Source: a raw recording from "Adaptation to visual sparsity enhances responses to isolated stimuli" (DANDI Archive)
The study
The authors image genetically targeted neurons of the motion-vision pathways in the optic lobe of living, head-fixed Drosophila, by two-photon microscopy, while the fly views light and dark patterns. They ask whether and how these neurons adapt to stimulus sparsity, that is, whether contrast changes are rare and isolated or dense. The optic lobe is built of repeating columns; neighbouring columns serve neighbouring points of the visual field.

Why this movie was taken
It is one of many recordings covering several ON- and OFF-pathway cell types, and was not chosen for what it shows, so it may be uneventful. Tm1 neurons (OFF-pathway medulla cells) express GCaMP6f (brighter = more calcium; driver R41G07AD with R74G01DBD) in a female, 2-7 days old. One plane, 930 nm excitation. Top: fluorescence. Bottom: difference from each pixel's median in this clip (grey none, white brighter, black dimmer). First minute of 13 min: 0 to 59.69 s, 195 frames, each averaging 4 raw frames at a stated 13 frames/s (the file also gives a conflicting 3), so about 0.31 s per frame. Background subtracted, smoothed, fixed contrast; bleaching uncorrected. Stimulus identity and times, and scale, are not recorded. Speckle is photon noise; paired black and white edges may be motion; faint stripes, stray stimulus light. The picture may be rotated or mirrored.

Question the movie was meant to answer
Does calcium in the Tm1 neurons change during visual stimulation, and if so where, when and in which direction?

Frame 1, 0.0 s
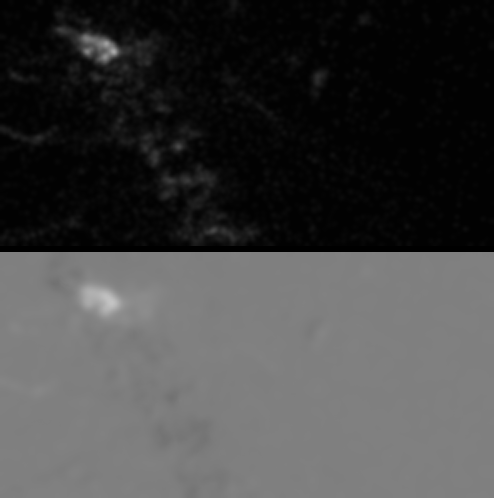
Tm1 neurons carry news of local darkening through the fly's optic lobe. From other work, each columnar cell receives much of its input from the lamina neuron L2, depolarises when light falls at its point in visual space, and sends a cholinergic axon through the medulla to the lobula, where it helps drive the direction-selective T5 cells. Depolarisation opens voltage-gated calcium channels, and GCaMP6f reports the calcium that enters. The experiment asks whether these responses change in size when contrast changes are rare rather than dense.

At the start, calcium-dependent fluorescence is uneven across the labelled arbor. An oblique band of small, dim patches is probably a layer of Tm1 arbors or terminals from neighbouring columns, and the thin processes beside it are probably neurites. The band sits slightly below its median for the clip, the opposite of what bleaching alone predicts early on, so these cells may be at low calcium. The compact structure at one end is the brightest and well above its median; I cannot tell whether it is a cell body or dense neurites. Its excess could be calcium, but the faint darkening on one flank leaves a shift in tissue position possible. One frame cannot show a visual response.

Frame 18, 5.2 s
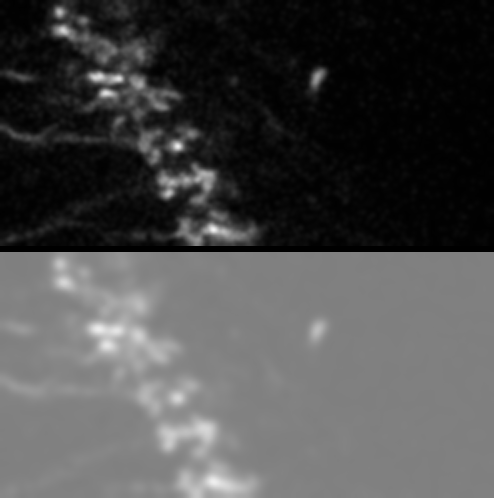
The Tm1 arbors respond first separately, then together, as expected of columnar cells that each watch one point in space. Over the first few seconds calcium is high in different clusters at different times: the compact structure at the start, its neighbours at one end of the band by 0.9 s, and a cluster further along at about 2.5 s. By 4.3 s all are back near their medians. Within the next 0.9 s nearly every cluster brightens, along with the thin neurites and an isolated patch across the neuropil.

Because the structures keep their places without paired dark edges, and the surrounding background stays dark, calcium entry explains this better than movement or stray light. Probably a large part of the visual field darkened, depolarising many columns through L2 and other inputs, but the stimulus is unknown.

I now read the compact structure as probably one column's arbor: its signal fell with the others, and it rises only modestly now, perhaps because its local input differs.

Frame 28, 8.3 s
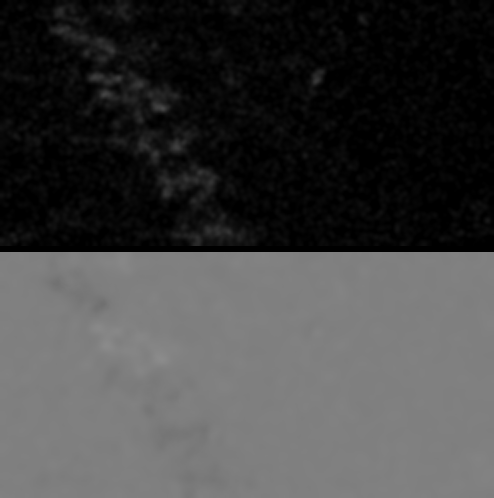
The Tm1 columns clear calcium quickly, then fire a second time about 2 s after the first, each with its own timing, so each column is probably following its own local input. The shared rise at 5.2 s has mostly collapsed within 0.6 s. One cluster in the upper part of the band stays above its median until 6.2 s, mainly on one side, so its cells may have depolarised later or for longer.

By 6.8 s the outermost arbors at the band's end are brightest, about five times their median. They lie beyond the compact structure that was bright at 0.0 s, which rises less, so this end of the band holds at least two separately driven parts. Two clusters further along have risen, while the cluster that lingered is still fairly low. At 7.4 s that cluster brightens on its opposite side as the outermost arbors fade. This strengthens the reading of separate arbors, possibly two within that cluster. The isolated patch rises and falls again too, perhaps as a deeper Tm1 arbor.

By 8.3 s nearly all are close to median. Brief calcium entry followed by rapid extrusion and GCaMP6f decay fits this. Patterned darkening could set the order, but without stimulus times I cannot test that, nor read adaptation from the unequal peaks.

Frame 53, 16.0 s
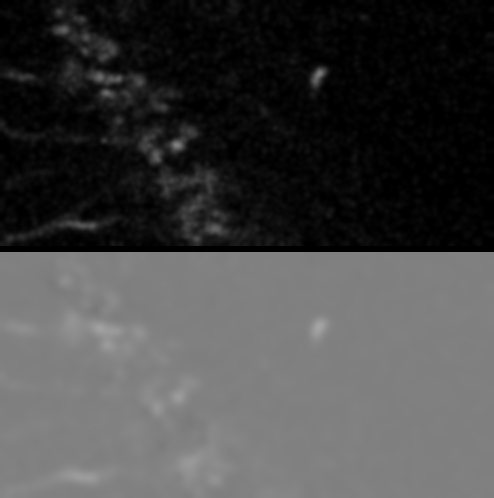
The Tm1 columns now fire in a steady rhythm, which points to repeated visual input rather than random activity. From the low at 8.3 s, calcium rises and falls four more times by 16.0 s, about 2 s apart like the two earlier rises. Within each cycle the outermost end arbors and the fourth cluster rise first, peaking near 8.9, 10.8, 12.6 and 14.8 s. The main part of the second cluster, the third cluster and the far end peak 0.3 to 0.9 s later, near 9.5, 11.4, 13.5 and 15.4 s. The groups that seem to take turns are therefore columns with different delays within one shared cycle.

Probably a flickering or moving light-dark pattern darkens different points at slightly different times; the order does not run steadily along the row, so one passing edge would not explain it. Intrinsic rhythm is less likely, but stimulus times are needed to decide. At 13.5 s a neurite leading into the third cluster brightens with it, as if calcium rises along one connected cell.

The isolated patch keeps the same beat but changes in size, weak at 11.4 s and strongest at 15.4 to 15.7 s, so it probably belongs to another column. The end arbors reach nearly the same peak in every cycle, so they show no clear adaptation.

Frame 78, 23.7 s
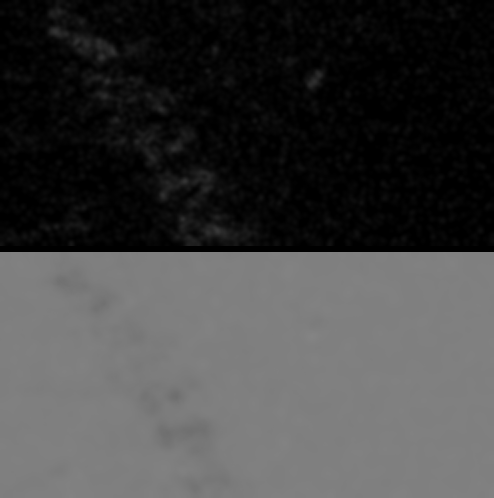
The Tm1 columns complete one more of their 2 s cycles and then fall silent, as if the repeating pattern gave way to steady or brighter light, until one brief response breaks the quiet. At 16.9 to 17.5 s calcium is high along the whole band in the usual order, end arbors first and second cluster later. The compact inner arbors join more strongly than at 5.2 s, so the size of a column's response is not fixed. The neurites do not rise as one: the one brightest at 16.0 s has faded by 17.2 s while others brighten, so they probably belong to different cells.

By 18.5 s calcium is close to median, and from 19 to 21.2 s the band lies 30 to 50% below it, probably its resting level, since activity raises the median. At 21.8 s the outermost end arbors jump to about four times their median. The outer side of the second cluster, the isolated patch and the neurite near the third cluster rise two- to four-fold, and the fourth cluster about two-fold. Nearly all is gone by 22.8 s, the patch fading last, and the band is at its low level again at 23.7 s. The arbors keep their places, so this is calcium entry and loss rather than movement.

The single response is weaker than the cycles in most columns. A weaker or briefer stimulus or adaptation could explain that; without stimulus times I cannot separate them.

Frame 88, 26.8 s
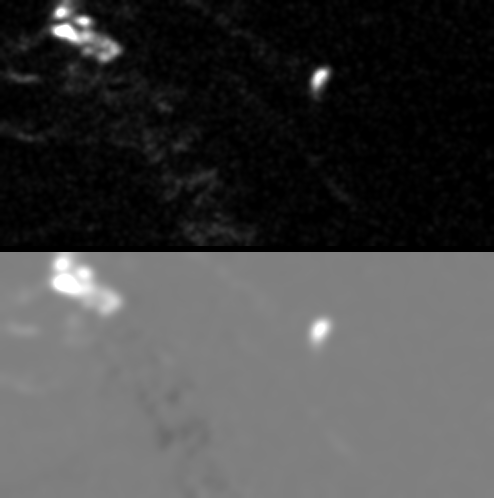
Calcium surges in a few Tm1 cells while their neighbours stay quiet, as expected if darkening reached only a small part of the visual field. The band stays low through 26.2 s. Within the next 0.6 s, the arbors at one end brighten intensely along with the isolated patch, while most other clusters remain at or slightly below median. A local rise this steep, with the arbors holding their places, points to calcium entry, not movement or stray light across the whole field.

The end arbors resolve into several spots of unequal brightness, perhaps branches of one cell or arbors of adjacent cells. Two neurites beside the band and a faint strand across the neuropil also brighten. I earlier placed the isolated patch in another column; firing with these arbors makes a shared cell or input possible, though it has also fired without them.

The strong response after a quiet stretch would suit recovery from adaptation, but a stronger local stimulus would do the same.

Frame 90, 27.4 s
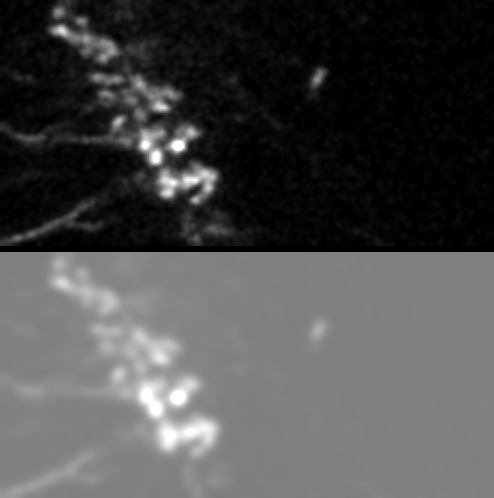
Calcium now sweeps along the row of Tm1 columns, as expected if a dark edge is crossing the visual field and reaching neighbouring columns in turn. At 26.8 s only the end arbors are high. By 27.1 s the inner end arbors peak and the second cluster rises, while columns beyond stay below median. By 27.4 s the third and fourth clusters are brightest, the end arbors have largely decayed, and the far end has barely begun to rise. So the surge I read as darkening of one small region was probably the start of this sweep.

The neurites follow the same order: the one leading into the third cluster rises by 27.1 s, and the next mainly by 27.4 s, consistent with each serving a different column. The isolated patch fades with the end arbors, which suggests it is a deeper arbor of a cell there, though its earlier independent firing argues against that. Spread between coupled cells could also give a wave, but the earlier out-of-order firing makes visual drive likelier.

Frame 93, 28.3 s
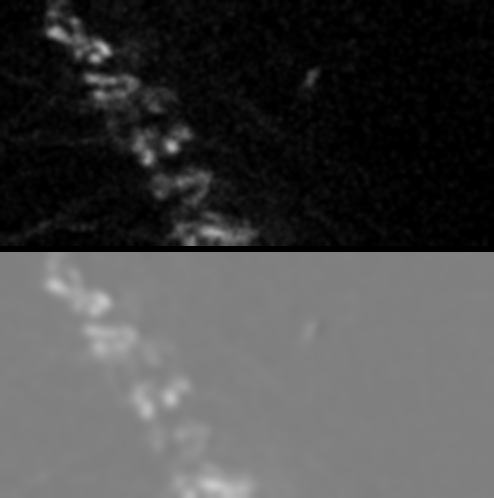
The wave of calcium finishes crossing the Tm1 row and a weaker one probably starts behind it, as if a second dark bar were following the first. By 27.7 s the fourth cluster and the far end are intensely bright while the second and third have faded, so the first sweep took about 0.9 s. The far end stays high at 28.0 s as the fourth cluster decays, and the neurites fade too.

Calcium rises again at the starting end: its outermost arbors at 27.7 s, then the inner ones by 28.0 s, and part of the second cluster and the third by 28.3 s. A moving grating would give this order. The second pass is smaller, which could be adaptation or a weaker stimulus. The tissue also shifts slightly sideways at 28.3 s, so a focus change may add to the latest rises.

The isolated patch only declines as the end arbors rise, which further weakens the idea that it belongs to a cell there.

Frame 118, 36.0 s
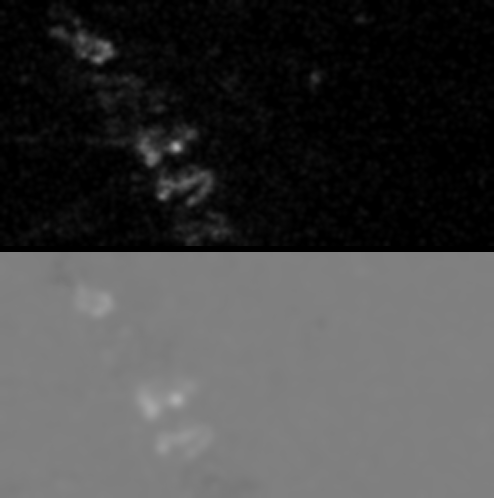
The Tm1 columns clear the calcium from the sweep, rest for several seconds, then respond in a scattered set, as if isolated dark spots replaced moving bars. By 29.5 s the whole band has dropped to or just below median, probably because the darkening ended and calcium extrusion outpaced entry. It stays low through 34.8 s, apart from small rises in the fourth cluster, the largest at 31.1 s, and a brief one in the lower arm of the branched neurite at 31.7 s. At 35.1 s the outer side of the second cluster brightens alone, then fades.

At 36.0 s calcium is up in the inner end arbors and the third and fourth clusters, while the second cluster, far end and isolated patch stay near or below median. A wave passing along the row would not light the second cluster first and then columns on both sides of it almost a second later, so separate local inputs are likelier than spread between cells. The outermost end arbors stay low beside their active neighbours, so they probably belong to another cell.

The third cluster lagged the fourth in most of the 2 s cycles, but they now rise together, so their relative timing is not fixed by the cells. This response is weaker than the surge at 26.8 s despite the rest, so quiet time alone does not set response size.

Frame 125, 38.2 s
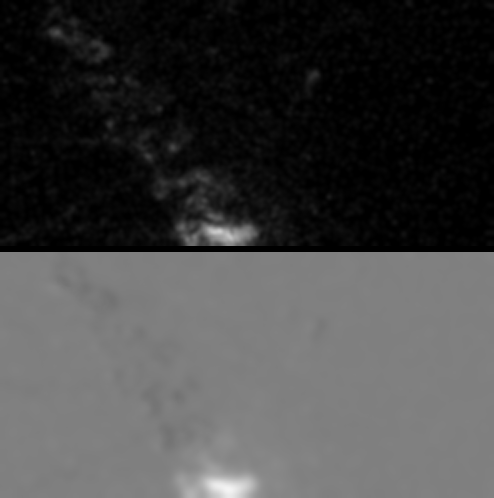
The Tm1 columns end their scattered response at different times, rest for about a second, then calcium surges at the far end of the row alone, as if darkening moved to a new patch of the visual field. By 36.3 s the inner end arbors have nearly returned to median and the fourth cluster is fading, while the third stays high; all three are near baseline by 36.6 s. The third column's input therefore probably lasted longer or came later, and the fast loss fits calcium extrusion and GCaMP6f decay.

From 36.9 to 37.8 s most arbors lie at or just below median. Within the next 0.3 s the far end brightens intensely, with only a trace toward the fourth cluster, while the other columns and the isolated patch stay low. There is no preceding wave along the row, so this is local drive or perhaps the start of a sweep in the opposite direction. The tissue shifts slightly and the active arbors meet the field's edge, so motion may add to the rise but is unlikely to explain its size.

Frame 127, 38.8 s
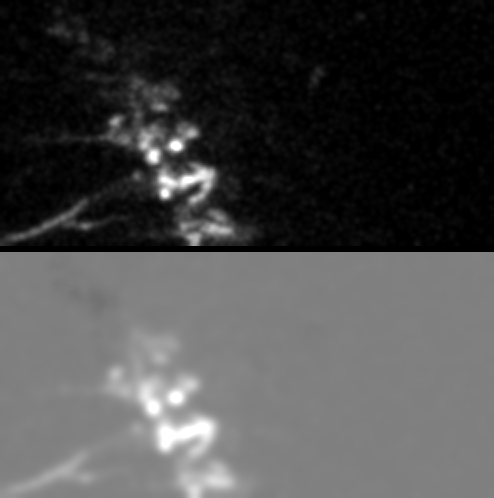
Calcium now sweeps along the Tm1 row in the opposite direction to the earlier wave, as expected if a dark edge crossed the visual field the other way. The far-end surge at 38.2 s was thus the start of a sweep, not an isolated local response. By 38.5 s the far end peaks and the fourth cluster is intensely bright, with the third just rising. By 38.8 s the far end is decaying, the third cluster has surged, and the second is beginning to rise, while the compact arbor's end stays slightly below median.

The pace is similar to the earlier sweep. The same columns respond in either order, which fits Tm1 cells signalling local darkening; in other work, direction selectivity first appears downstream in T5. A wave through coupled cells could also reverse, so visual drive remains an inference.

The branched neurite brightens about one frame after the fourth cluster. If it belongs to that column, calcium probably rises later there than in the arbor.

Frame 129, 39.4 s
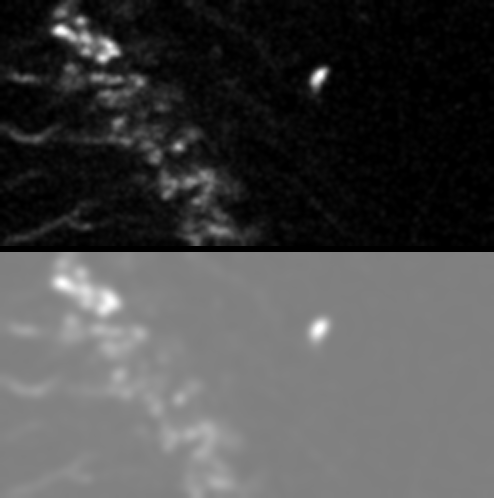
The Tm1 columns complete the reverse sweep, with calcium arriving last at the end where the first sweep began. At 39.1 s the second cluster is high and the inner end arbors are rising, while the outermost ones are still near or below median. By 39.4 s the whole end group is intensely bright. Crossing the row takes about 1.2 s, near the earlier 0.9 s given 0.3 s frames. The columns passed earlier have decayed but stay modestly above median, perhaps from slow indicator decay or some continued input.

The isolated patch surges with the end arbors, as it did at 26.8 s, now after the other columns instead of before them. I was too quick to weaken that link: matching timing in both directions suggests it shares their point in visual space, perhaps as a deeper arbor of a cell there.

The neurite reaching the third cluster rises at 39.1 s with a spot on that side, after the cluster's main spots peaked, so it probably belongs to a neighbouring, later-driven cell.

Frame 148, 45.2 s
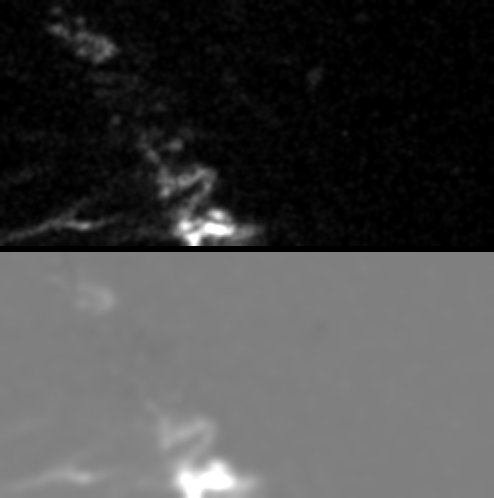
The Tm1 columns clear the calcium left by the sweep while a weaker rise follows it, then rest and respond in a shifting subset that ends in a strong far-end surge, probably as darkening moves across part of the visual field. As the end arbors and isolated patch fall, calcium rises again in the third cluster at 39.7 s, the outer side of the second at 40.0 s and the rest of the second at 40.3 s. This follows the sweep's direction, so a weak following bar is likelier than residual calcium, although the far end also rises again only at 40.3 s.

Most are near median by 41.2 s. At 41.5 s the neurite side of the third cluster and its neurite brighten briefly, then the end arbors at 41.8 s, and all are low by 43 s.

At 44.3 s the third cluster and outermost end arbors rise. By 45.2 s those have faded, the inner end arbors and fourth cluster are modestly raised, and the far end is intense. Both pairs shift the way the first sweep ran, so two bars moving that way could explain it, but the second cluster stays low and the surge is much larger, so separate local darkenings remain possible.

The branched neurite brightens with the far end while the fourth cluster is only modest, so I may have tied it to the wrong column. The isolated patch stays quiet despite the weak inner-end rise, so its link there is not strict.

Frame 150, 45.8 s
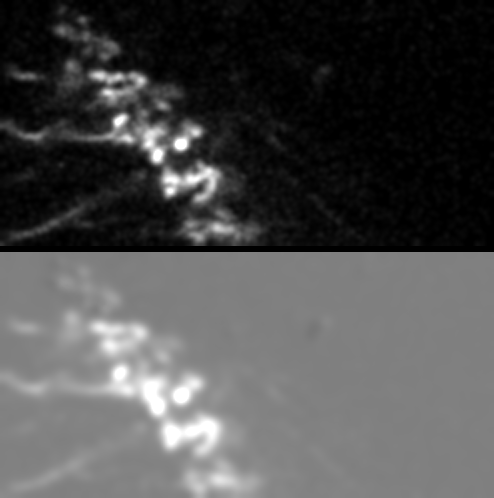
The Tm1 columns carry a second reverse sweep, so a dark edge probably crossed their part of the visual field in that direction again, about 7 s after the first. The far-end surge at 45.2 s was its start, not two bars moving the other way as I suggested. By 45.5 s the fourth cluster is intense and the third is rising; by 45.8 s the third and second are bright, while the far end has lost most of its calcium. The end arbors are only slightly raised and the isolated patch stays low, as expected if the edge has not yet reached their shared point.

The branched neurite's arms now separate: the lower brightens with the far end, the upper with the fourth cluster, and the lower then fades first. They probably belong to two cells that run together, which explains my conflicting assignments. The neurite reaching the third cluster rises and peaks with its adjoining spots, so these are probably one cell. A slight tissue shift cannot produce this ordered brightening.

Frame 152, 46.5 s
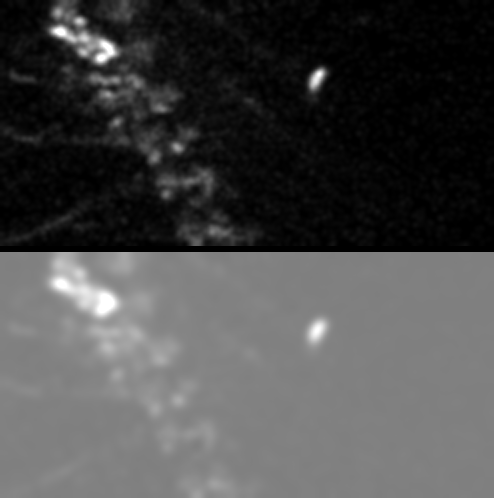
The second reverse sweep completes its passage along the Tm1 row and then reaches the isolated patch, as if the dark edge moved on to a point beyond the imaged columns. By 46.2 s the end arbors are intensely bright, about 1 s after the far-end surge and close to the first reverse sweep. The third and fourth clusters and their neurites have already lost about half or more of their calcium.

The side of the second cluster away from the neurites is still climbing at 46.2 s when its other side is already near its peak. In the first reverse sweep that side led instead. This supports two cells there, and suggests that the two dark edges moved at different angles rather than repeating one direction.

The isolated patch is just rising at 46.2 s and surges at 46.5 s, while the end arbors decay and a diffuse patch beside them brightens. At 26.8 and 39.4 s it rose together with the outermost end arbors; now it lags them by about 0.3 s. A deeper arbor of the same cell should keep a fixed timing, so the patch probably belongs to another column, whose point is displaced from theirs along this edge's path. The 0.3 s frames make this tentative.

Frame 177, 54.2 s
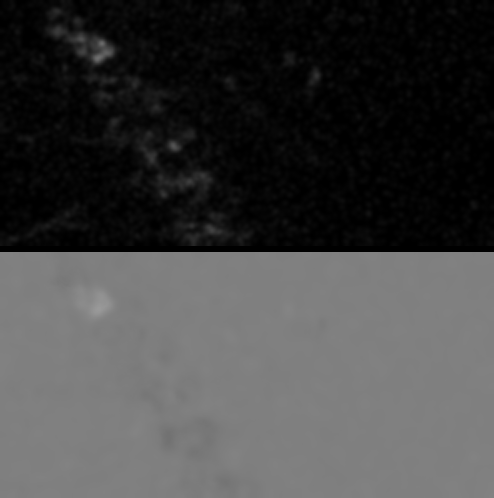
The Tm1 columns clear the calcium left by the sweep, then return to small, local responses, probably because moving edges have given way to patchy darkening. By 47.7 s the end arbors are near median and the isolated patch is still fading. The first response is the largest: at 48.3 to 48.6 s the fourth cluster more than doubles, with the third, the far end and most of all the branched neurite's lower arm. At 48.9 s the third cluster is brightest as the fourth fades. The patch and the lower arm then rise at 49.5 s.

At 50.5 s the fourth cluster and far end are slightly raised again after falling below median. Most are near median at 51.7 s. The third cluster then rises alone at 52.9 s and the inner end arbors at 54.2 s. These steps are slower than the roughly 1 s sweeps, recur in the same columns and largely skip the second cluster, so separate local inputs fit better than one edge.

At 52.9 s the fourth cluster lies about 40% below median beside the active third, but it sat equally low in the quiet stretch after 19 s, so this is probably its resting level and not inhibition. The outermost end arbors stay low at 54.2 s, again suggesting a separate cell. These responses are far smaller than the sweeps, but weaker local stimuli would explain that as well as adaptation.

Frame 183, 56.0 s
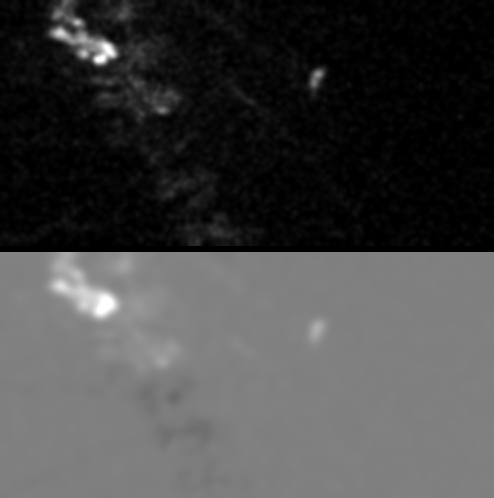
The Tm1 columns probably begin another sweep from the end group, about 29 s after the earlier one, as if a dark edge were entering from the isolated patch's side of the visual field. The local response first dies away: the inner end arbors return to median by 54.8 s, and the far end and outermost end arbors show only traces at 55.1 to 55.4 s. The isolated patch then surges at 55.7 s while the end arbors are still low. By 56.0 s it is fading as the whole end group becomes intensely bright, the diffuse patch beside that group brightens and the second cluster starts to rise.

The patch now leads, having lagged in the last reverse sweep and coincided with the outermost end arbors at 26.8 s. The inner end arbors also rise slightly before the outermost ones, whereas at 26.8 s they rose after them. So this edge probably enters at a different angle from the first. The patch's changing lead and lag support a separate column, and argue against a fixed delay within one cell.

The third and fourth clusters stay at their low resting level, probably because the edge has not reached them. Until they respond in turn, a dark region confined to this end remains possible.

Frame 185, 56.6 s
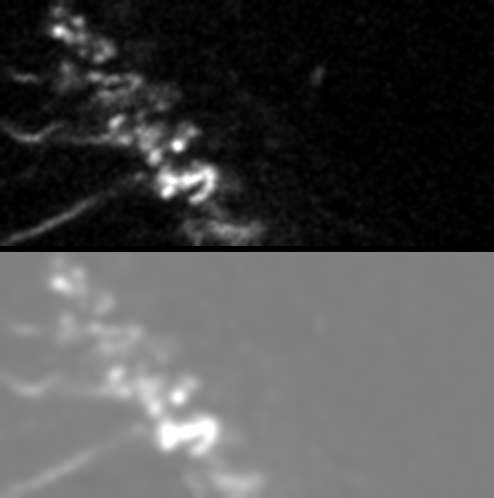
The Tm1 columns now respond in turn, so a dark edge probably is crossing from the end group toward the far end; this rules out the confined dark region I left open. By 56.3 s calcium is high in the second and third clusters while the fourth is only at median. By 56.6 s the fourth is intense, the far end is rising, and the second cluster, end arbors and isolated patch are decaying. From end group to fourth cluster takes about 0.6 s, close to the sweep near 27 s, so an edge of similar speed probably returned, with no obvious weakening of the response in the row.

The far end is slightly below median just before it rises. It lies no lower than in earlier quiet stretches, so this is probably its resting level and needs no inhibition to explain it.

The outermost end arbors peak after the inner ones, the reverse of 26.8 to 27.1 s, so position along the band does not strictly give visual order. The neurite reaching the third cluster nearly doubles as its adjoining spots stay high and the second cluster fades, supporting one cell there.

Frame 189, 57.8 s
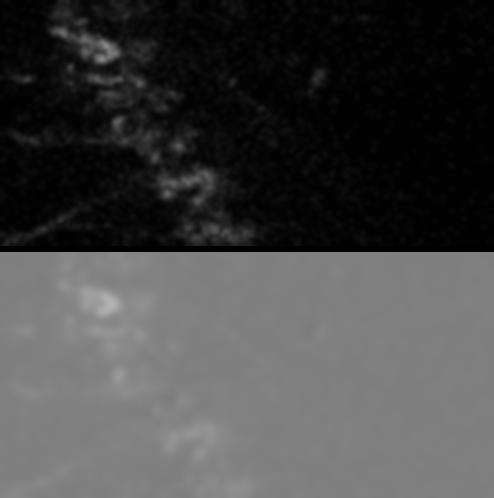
The Tm1 columns complete the sweep as the far end surges at 56.9 s, about 0.9 s after the end group. The fourth cluster is already losing calcium then. The lower arm of the branched neurite appears with the far end, after the upper arm rose with the fourth cluster, which again supports two cells.

The arbors and neurites have risen in almost exactly the reverse of their order at 45 to 46 s, while they match the sweep near 27 s only roughly; that one was itself reversed closely at 38 to 39 s. Probably dark edges crossed along two axes, both ways on each. Tm1 cells that report only when their own point darkens would give such mirror images.

A smaller rise follows at 57.2 s in the end arbors, second cluster and thin neurites, while the fourth and far end keep decaying, so motion or stray light is unlikely. It echoes the weak second pass near 28 s, but it rises in all these places at once, fades without reaching the fourth, and again has no surge of the isolated patch before it. My second-bar reading is therefore less secure; a local darkening or rebound input could do this.

By 57.8 s calcium is falling, probably through extrusion and indicator decay, but the inner end arbors, second cluster and thin neurites are still about two to three times their medians.

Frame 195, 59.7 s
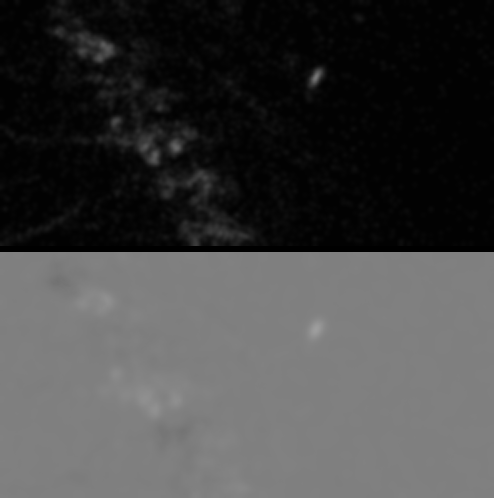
The Tm1 columns return to small, separate responses, probably because the dark edge has passed and patchy darkening now reaches single points. The inner end arbors, still raised, peak again at 58.5 to 58.8 s at nearly four times their median and fall close to it by 59.7 s, while the outermost end arbors slip just below it. Two cells with different input would explain this, though a small tissue shift may add to the dip.

In the third cluster, the outer spot brightens with its neurite at 58.2 s, but the spots on the other side rise only at 59.4 to 59.7 s, when that neurite is weak. This strengthens the case for two cells there.

The isolated patch rises with the inner end arbors at 58.5 s, fades, then rises again from 59.4 s as they fall. The first rise could be shared input, but the second is the patch's own, so it still behaves as a separate column. It might be leading another sweep, but the clip ends too soon to tell. Across the minute, calcium rises locally, in a 2 s rhythm or in ordered sweeps, with no clear adaptation; linking these to particular stimuli needs the missing times.

